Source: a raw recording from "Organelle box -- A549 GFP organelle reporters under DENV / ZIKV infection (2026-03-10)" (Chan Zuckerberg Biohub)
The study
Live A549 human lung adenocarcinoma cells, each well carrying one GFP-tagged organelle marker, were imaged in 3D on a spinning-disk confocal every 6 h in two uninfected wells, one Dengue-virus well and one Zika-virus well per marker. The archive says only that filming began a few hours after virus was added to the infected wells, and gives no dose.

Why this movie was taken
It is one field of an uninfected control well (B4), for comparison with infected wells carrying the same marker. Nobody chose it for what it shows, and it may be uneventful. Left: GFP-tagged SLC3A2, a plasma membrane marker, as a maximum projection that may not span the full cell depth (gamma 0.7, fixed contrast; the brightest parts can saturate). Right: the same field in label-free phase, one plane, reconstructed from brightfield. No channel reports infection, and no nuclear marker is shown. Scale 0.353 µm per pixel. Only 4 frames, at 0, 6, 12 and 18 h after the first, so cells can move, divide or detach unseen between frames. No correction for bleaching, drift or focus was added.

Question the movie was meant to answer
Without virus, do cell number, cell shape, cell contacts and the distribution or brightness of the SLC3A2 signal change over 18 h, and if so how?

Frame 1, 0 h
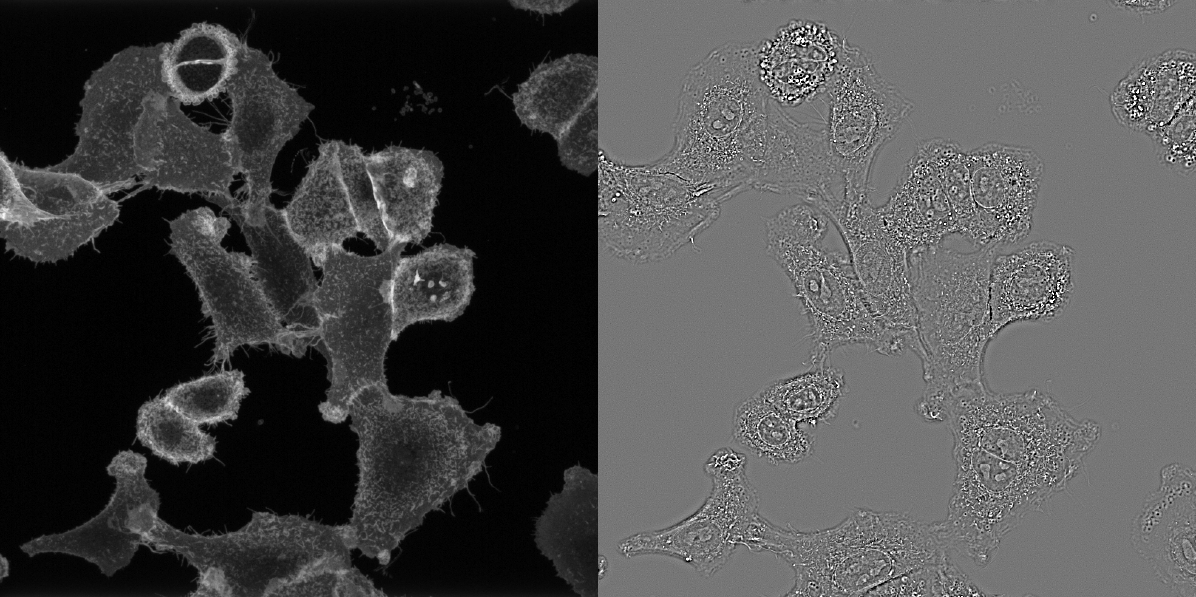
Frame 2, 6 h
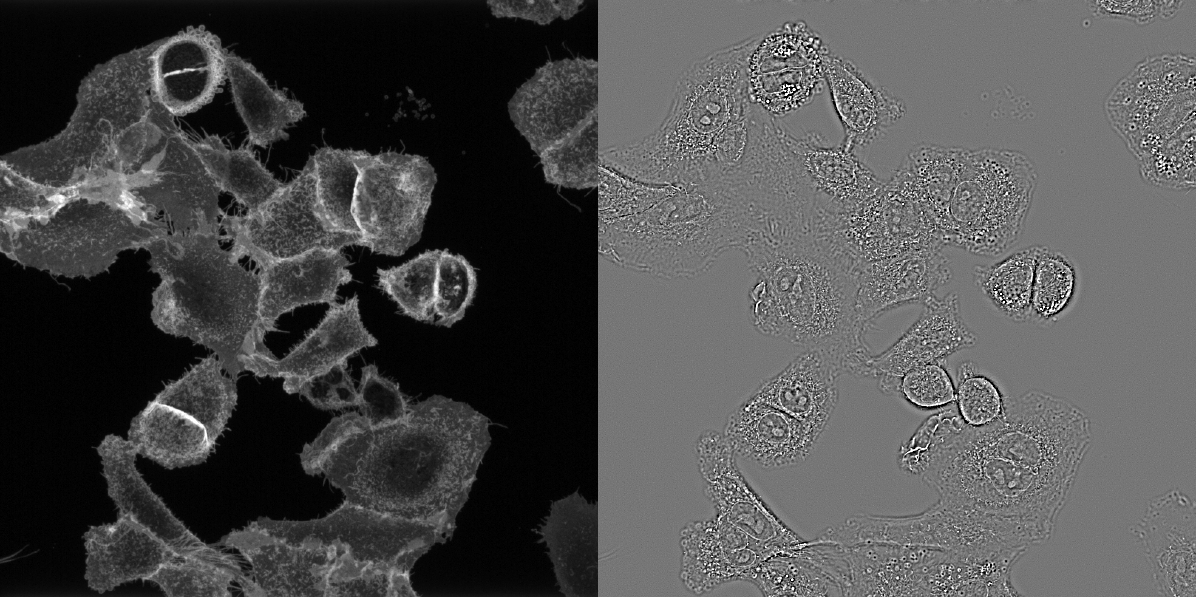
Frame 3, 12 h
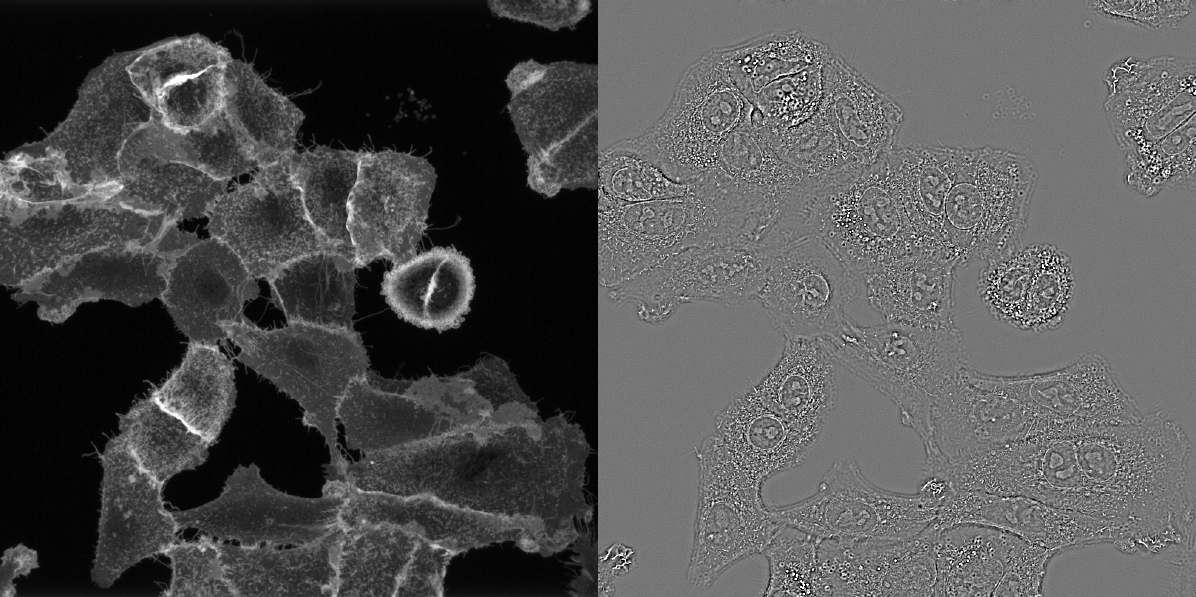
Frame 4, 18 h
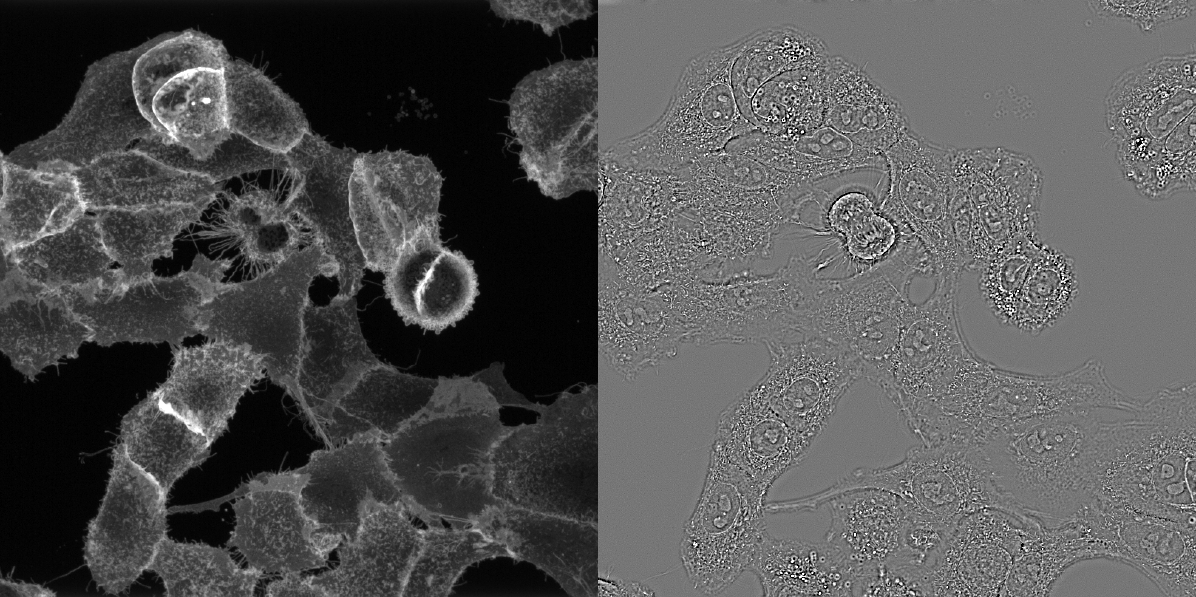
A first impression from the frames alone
Interphase cell pairs hold a round, blebbing, partitioned state for at least 6 h, and one pair leaves it. Frames: each doublet is round in two successive frames, with a straight SLC3A2-rich partition, a rim crowded with ring-shaped bulges and an interphase-like nucleus in each half. The top pair later loses its blebs and roughly doubles its footprint, while the right-hand pair enters the same state only after 6 h, when it was still tapered. Known: abscission can take hours, but daughters usually respread soon after mitosis, and apoptotic blebbing is not normally followed by respreading. Inference: this is a reversible state of high cortical contraction or weak substrate adhesion shared by two coupled cells. Because the right-hand pair was less round at 6 h than at 12 h, simple persistence of mitotic rounding does not explain it. Both cells of a pair change together, which suggests a shared mechanical or inherited state.

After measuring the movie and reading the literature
Two joined cell pairs stay domed and blebby
In one uninfected lung-cancer cell field, two joined cell pairs (at least one very probably new sisters) were tall, bleb-covered domes in two successive pictures 6 h apart, and one of the two later flattened.

What limits this result comes first. No cause can be tested here: height, adhesion, myosin and the hours between frames were not recorded. Three attempts to measure blebs automatically failed on blebs plain to the eye. Blebs are therefore a visual finding, though in two channels.

Two cell pairs in one uninfected field are compact domes divided by a straight, bright SLC3A2-rich wall, with a rim of ring-shaped bulges. Both look so in two successive frames. One of the two, the top pair, later loses its blebs while its hand-outlined footprint rises from 562 to 964 µm², 1.7-fold. The other is still domed when the movie ends. Debris shows no drift.

The right pair's history is the useful addition. One cell at 0 h becomes two at 6 h with the sharp phase edges of recent division, so they are very probably sisters. At 12 and 18 h both have interphase-like nuclei, yet the pair covers about the mother's area. It is still tapered at 12 h and round only at 18 h.

Is that unusual? Among six freshly divided-looking pairs that could be followed for 6 h, picked by eye, five were no longer rounded pairs and only this one was. The sample is small and was not blinded, but late respreading is the exception in it.

I favour sisters that respread late and keep spare membrane in blebs, at about 55%. Rounded cells are known to store membrane this way (PMC4807848, a check, the nearest paper opened). Several results cut against a simple version. Dense blebs at the right appeared after division rather than persisting from it. In another uninfected well a blebby new pair flattened within 6 h, and an unequal pair stayed dark-centred without a dense bleb rim. Blebs and delayed spreading may thus be separate. The first reader's shared contractile state stays possible at about 25%.

The dark centre could be produced by the projection, if it misses the tops of tall cells; other rounded cells show it too. The projection cannot explain the partition or blebs, which also appear in single-plane phase. Gamma and saturation affect grey ratios, so those are only descriptive. Picking a few striking pairs may exaggerate the pattern.

None of five other movies shows the full pattern; three show partial forms. Spontaneous blebbing in a few per cent of untreated cancer cells is in print (PMC10778383). What remains new is one small example. No pair shows both entry and exit, so a reversible state of its own is not shown.

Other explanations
1. Shared high-contractility interphase state (the first reader's): about 25%. For: blebs became dense after division at right; the top pair later lost them. Against: nothing excludes it, but no myosin or adhesion data support it, and membrane stored on a domed cell would look the same. It could coexist with the best explanation.

2. Different cells, or repeated rounding and flattening between frames: about 10%. For: 6 h gaps. Against: nearly the same places and partition directions; right pair isolated at 6 h.

3. Early cell-in-cell invasion between sisters: about 5%. For: crescent and arc at 18 h in the top pair only. Against: no engulfment seen.

4. Dying cells: about 3%. For: blebs. Against: intact nuclei, sharp partition, top pair flattens. One ZIKV_15 pair does end as a blebbed, broken cell at 18 h, so this is not zero, and the right pair's end is unseen.

5. Imaging artefact: under 2% for the pairs themselves; projection does affect the dark centre.

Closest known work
Nearest: PMC4807848 (passages opened): rounded CHO cells store excess surface in dense bleb-like protrusions. Same: bleb-packed rim on rounded cells. Differs: rounding within minutes after detachment; no joined pairs over hours.

PMC10778383 (passages opened): 0-5% of untreated adherent HT1080 cells bleb spontaneously; drug-induced blebbing is reversible. Same: an uncommon blebbing state in untreated cancer cells. Differs: single cells, another line.

PMC7614879 (passages opened): daughters' respreading after mitosis depends on adhesion and contractility. Differs: measured over minutes; active Ras speeds early respreading.

PMC5505699 (passages opened): mitotic rounding can drive entosis, including between daughters. Differs: engulfment completed.

PMC6039982 (passages opened): tracked A549 sisters share features such as vacuoles. Differs: toxin-treated; no domed pair in the passages read.

Left as new: only the example itself, a joined A549 pair still domed and blebby in interphase hours after division. Seen in search results only, not opened: PMC13286362, PMC6481720.

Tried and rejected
- Drift: rejected.
- Dark centre as a marker: rejected; mitotic cells, single cells and gaps score as high.
- Contour roughness, ring template and closed-ring score as bleb measures: all failed on visible blebs, so none counts as evidence for or against.
- Automatic 12 h area of the right pair: replaced by hand outline.
- Blebs as a cause or requirement of staying domed: not supported.
- Completed entosis: not seen.
- Classic work on blebs in the G1 phase: searches gave no open copy; not used.

